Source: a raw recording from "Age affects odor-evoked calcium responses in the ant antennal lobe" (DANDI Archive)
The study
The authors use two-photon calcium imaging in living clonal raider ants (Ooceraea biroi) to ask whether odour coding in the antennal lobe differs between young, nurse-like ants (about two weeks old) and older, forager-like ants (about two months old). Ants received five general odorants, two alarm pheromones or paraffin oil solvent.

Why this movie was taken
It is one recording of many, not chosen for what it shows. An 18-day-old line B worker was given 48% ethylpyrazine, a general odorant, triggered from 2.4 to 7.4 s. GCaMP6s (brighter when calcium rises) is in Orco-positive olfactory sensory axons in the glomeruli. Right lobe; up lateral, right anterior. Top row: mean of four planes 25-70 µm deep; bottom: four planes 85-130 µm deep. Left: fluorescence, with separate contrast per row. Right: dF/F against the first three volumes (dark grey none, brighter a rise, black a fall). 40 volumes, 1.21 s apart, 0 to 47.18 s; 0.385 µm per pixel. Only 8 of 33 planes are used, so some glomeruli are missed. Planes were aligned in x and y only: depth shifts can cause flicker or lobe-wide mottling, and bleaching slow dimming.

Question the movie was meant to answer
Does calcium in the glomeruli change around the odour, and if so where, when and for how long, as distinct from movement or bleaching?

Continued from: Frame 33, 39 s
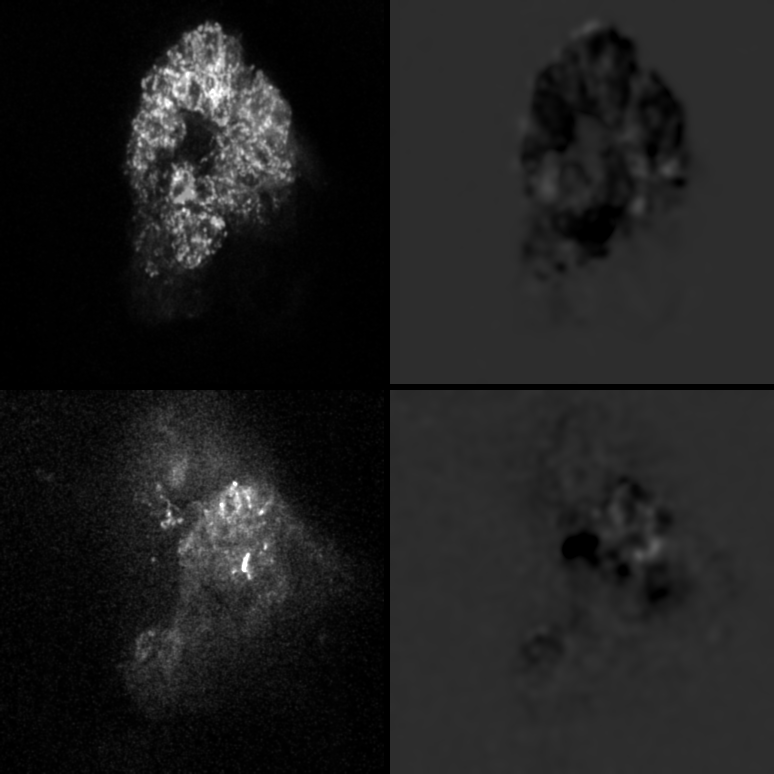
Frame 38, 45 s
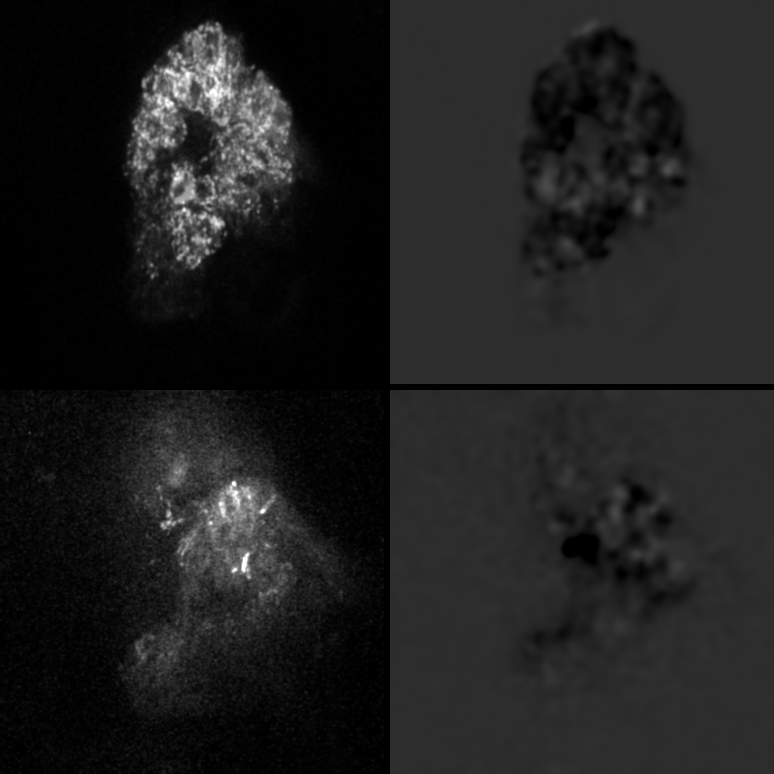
The fine mottling lost at 39 s returns within one volume, so the lobe probably slid back toward its earlier depth. The sensory terminals show no new firing, now nearly 38 s after the valve closed. The anterior spots and the posterior rise sharpen from 40 s, regain part of their lost signal by 41 s and largely hold it to 44 s. That rebound with no new odour means their drop at 39 s was mainly displacement, so I would no longer credit calcium clearance for it.

Where the medial-posterior cluster meets the rest of the lobe, the loss narrows to a strip along the cluster's anterior edge by 41-42 s, widens at 44 s, then breaks up and weakens at 45 s. Inhibition of fixed glomeruli should not wander like this.

Deeper, the short lateral process reappears and the medial-posterior outlines blur, reversing the 39 s state, while the compact posterior loss stays, perhaps a lasting offset. The anterior patch has stopped declining, staying about 9 points of dF/F above the rest of the shallower neuropil since 34-36 s. Its slow fall before then fits calcium clearing; the flat remainder could be continued weak firing, uneven bleaching or a depth offset.

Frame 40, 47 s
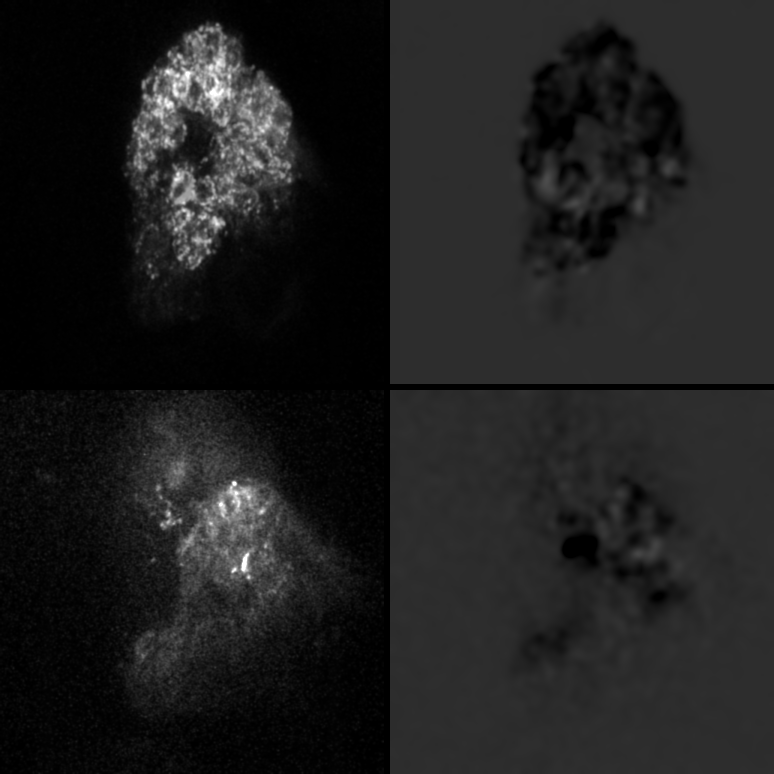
The lobe jolts once more and settles, and the anterior sensory terminals end the recording largely recovered, almost 40 s after the valve closed. At 46 s, gains and losses sharpen across the shallower neuropil: the posterior rise strengthens, and losses deepen beside the dark core, between the anterior spots and along the medial-posterior cluster's anterior edge, while the spots themselves weaken slightly. By 47 s most of this contrast has eased. Firing in one set of axons would not deepen losses elsewhere and reverse within a volume, so this is probably displacement. Deeper, the short lateral process fades again, while the compact posterior loss stays fixed.

The anterior patch is the one probable response to ethylpyrazine. Averaged over its terminals, it rose at 8-11 s, held to about 18 s and declined slowly to a small residue by 34-36 s, while the movement came and went. A repeat ethylpyrazine trial on this ant gave a rise at the same site with nearly the same time course; a trial with an alarm pheromone gave only a much smaller one. Other weak responses could be hidden beneath the motion or lie in unshown planes, and solvent trials would be needed to exclude a movement locked to the air pulse.

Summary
Olfactory sensory axons carry odour signals from the antenna into the antennal lobe's glomeruli, where, as known from other work, axons sharing a receptor generally converge. Odour-driven spikes let calcium into their terminals, which GCaMP6s reports. Projection neurons and interneurons are unlabelled, so only this input stage was visible.

The terminals were quiet from 0 to 4 s apart from weak mottling. At 5 s, losses appeared across the shallower neuropil without any whole-glomerulus rise. A compact rise emerged among anterior terminals at 7-8 s, broadened by 11 s, held to about 18 s and then declined slowly. Its lateral part was almost level with its surroundings by 34 s; its medial part broke into two spots at 27 s, which lasted weakly to the end. Meanwhile gains and losses elsewhere shifted abruptly and sometimes reversed, notably at 18-19, 36, 39-41 and 46-47 s, as glomerular outlines changed at both depths. The lobe was probably moving repeatedly through the optical planes, distorting the response and masking any weaker ones.

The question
Probably yes, in one place. Calcium rises in a patch of anterior terminals in the shallower planes, distinct at 8 s, just after the valve closes, and full by 11 s. Averaged over the patch, it stays about 21-26 points of dF/F above the rest of the shallower neuropil to 22 s, then falls to about 10 by 34 s and flattens. That course is smoother than the motion around it, and no comparable region elsewhere in the lobe gained as much. A repeat ethylpyrazine trial on this ant showed the same rise at the same site, two other ants given ethylpyrazine showed rises near the anterior edge, and an alarm pheromone in this ant gave a much smaller rise, hard to separate from motion. Solvent trials were not compared, so some displacement locked to the air pulse cannot be excluded, and the late residue may be a depth offset or uneven bleaching. The spots' joint drop and partial rebound with the posterior rise at 39-41 s are mainly displacement. The losses at 8, 22, 38 and 47 s wander between regions, unlike inhibition of fixed glomeruli, and change too abruptly for bleaching, which may still contribute slow dimming. A strong, widespread response in the shown planes is unlikely; other weak or unshown ones remain possible.

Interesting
1. The lobe's first large shift came about 2.4 s after the odour trigger, and signal fell by a similar amount in the same volume of the repeat trial. The ant may have moved in response to odour or airflow, or muscle or gut activity may have displaced the brain by chance. Movement is likely; its link to odour is a guess that the repeat makes more plausible. Filming the antennae and mouthparts across odour and solvent trials, with a calcium-insensitive marker, would test this.

2. Some glomeruli, including one beside the dark core, appear as bright rings around dim centres. Sensory terminals may concentrate at the rim, as in honeybee glomeruli, leaving the centre to other neurites. I am moderately confident, since optical sectioning also affects outlines. High-resolution stacks with projection-neuron and synaptic labels would test it.

3. A bright posterior spot in the deeper planes dimmed at 5-6 s, returned at 8 s, then faded into a compact loss that was lasting from about 24 s. It is probably an axon bundle leaving the imaged planes; loss of spontaneous calcium is less likely. Following it through all 33 planes, with longer pre-odour recordings, would distinguish these.

